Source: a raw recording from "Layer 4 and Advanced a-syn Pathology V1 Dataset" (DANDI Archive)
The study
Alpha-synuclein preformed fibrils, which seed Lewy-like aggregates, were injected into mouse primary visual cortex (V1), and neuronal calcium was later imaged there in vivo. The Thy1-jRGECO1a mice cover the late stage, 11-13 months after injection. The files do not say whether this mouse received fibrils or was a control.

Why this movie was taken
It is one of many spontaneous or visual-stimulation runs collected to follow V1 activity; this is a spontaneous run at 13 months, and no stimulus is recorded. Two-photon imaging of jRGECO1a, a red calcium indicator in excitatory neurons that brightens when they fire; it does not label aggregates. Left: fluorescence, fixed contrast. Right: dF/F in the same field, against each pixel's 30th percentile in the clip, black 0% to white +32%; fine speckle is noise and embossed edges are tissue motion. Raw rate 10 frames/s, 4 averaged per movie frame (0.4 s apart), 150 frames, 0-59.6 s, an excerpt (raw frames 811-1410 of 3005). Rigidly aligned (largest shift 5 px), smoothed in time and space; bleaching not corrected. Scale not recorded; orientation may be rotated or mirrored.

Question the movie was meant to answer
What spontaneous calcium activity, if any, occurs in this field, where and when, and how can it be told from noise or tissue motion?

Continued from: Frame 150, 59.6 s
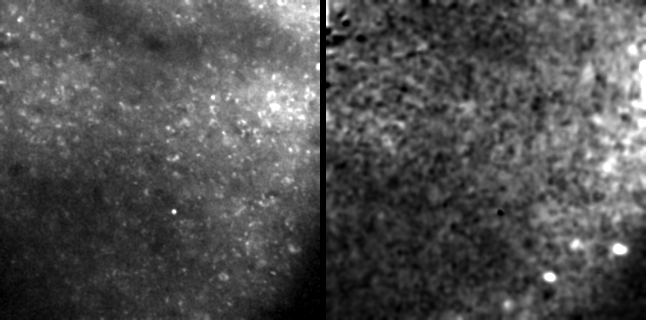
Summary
Excitatory neurons in this mouse's visual cortex report firing through jRGECO1a: spikes admit calcium, the indicator brightens, and clearance dims it. The population alternated between near silence and brief shared activations, probably synchronous input loading calcium into the neuropil. Broad rises came irregularly, including around 3.2, 5.2, 8.8, 11.6, 14.2, 16.4, 20.0, 23.6, 30, 34.0, 38, 40, 44, 47.6, 52.4, 58.0 and 59.6 s. Most favoured the flank with the brightest somata and faded within one to a few seconds; quiet periods followed, for example around 24.8 and 46 s. Individual neurons added compact transients on their own schedules. Two lower-flank cells were active together around 20, 38, 44 and 58 to 59.6 s, the outer also at 3.2 to 5.6 s. One opposite-flank soma returned at 16.4, 31.2, 44.4 and 53 s, another at 3.2 and 20.0 s, and a soma beside the compact body at 13.6 and 17.6 s. Tissue movement or softer focus accompanied the larger episodes but not all the smaller ones, so arousal or movement may drive both; behaviour was not provided. The last activation was still rising at the end.

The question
Partly answered. Spontaneous activity is convincing in a few somata, whose signals are compact, stay put, decay and return. The best evidence is the lower-flank pair (20.0-22.0, 37.2-41.2, 43.6-45.2 and 57.6-59.6 s, the last without final decay), the recurring opposite-flank somata, and an upper-field neuron at 3.6-6.4 s. Noise speckle rarely recurs at one site; displacement makes paired bright and dark edges, as at the compact body. The diffuse rises are probably neuropil activity. Support is best where the tissue stayed still and the rings sharp (8.8, 11.6, 14.2 and 23.6 s), or where the signal grew as focus recovered (38.0 and 59.6 s). The largest sharpness loss came at 43.6-44.4 s, so focus could contribute there, though the signal nearly doubled while focus held. In a steadier run from another mouse, weak diffuse rises also recur without consistent softening. One border streak (30-32 and 44-45 s) is probably stretched edge pixels. A different border structure brightens repeatedly without matching tissue shift and is probably active, but is cut off. Nothing here reveals an effect of alpha-synuclein.

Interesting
1. The same two lower-flank neurons repeatedly joined shared episodes together, while one opposite-flank soma recurred on a largely different schedule. The lower pair was nearly silent during several rises in still tissue (8.8, 11.6 and 23.6 s) and strong in episodes with movement, so these cells may follow arousal or locomotion. Recurrence is fairly certain; an ensemble or a behavioural link is speculative with so few events. Motion-corrected traces from the full run, compared with shuffled event times and running or pupil records, would test it.

2. Shared rises usually favoured one flank, although dF/F is scaled to each pixel's baseline. Input or excitability may be graded across the cortex, but uneven expression, background light or tilted movement could mimic this; the map also damps dim regions, so confidence is low. A calcium-insensitive second fluorophore, pupil and running records, and retinotopic mapping would help.

3. The intensely bright compact body showed only displacement-like changes, never a clear transient. It could be indicator trapped in lysosomes, which jRGECO1a is known to form and which respond weakly [PMC4846379, PMC6181368], an unhealthy, indicator-filled cell, or autofluorescent material such as lipofuscin. Its lack of convincing activity is moderately certain, its identity unknown. Spectral imaging, a z-stack and matched histology, including LAMP-1 and phosphorylated alpha-synuclein staining, could identify it.

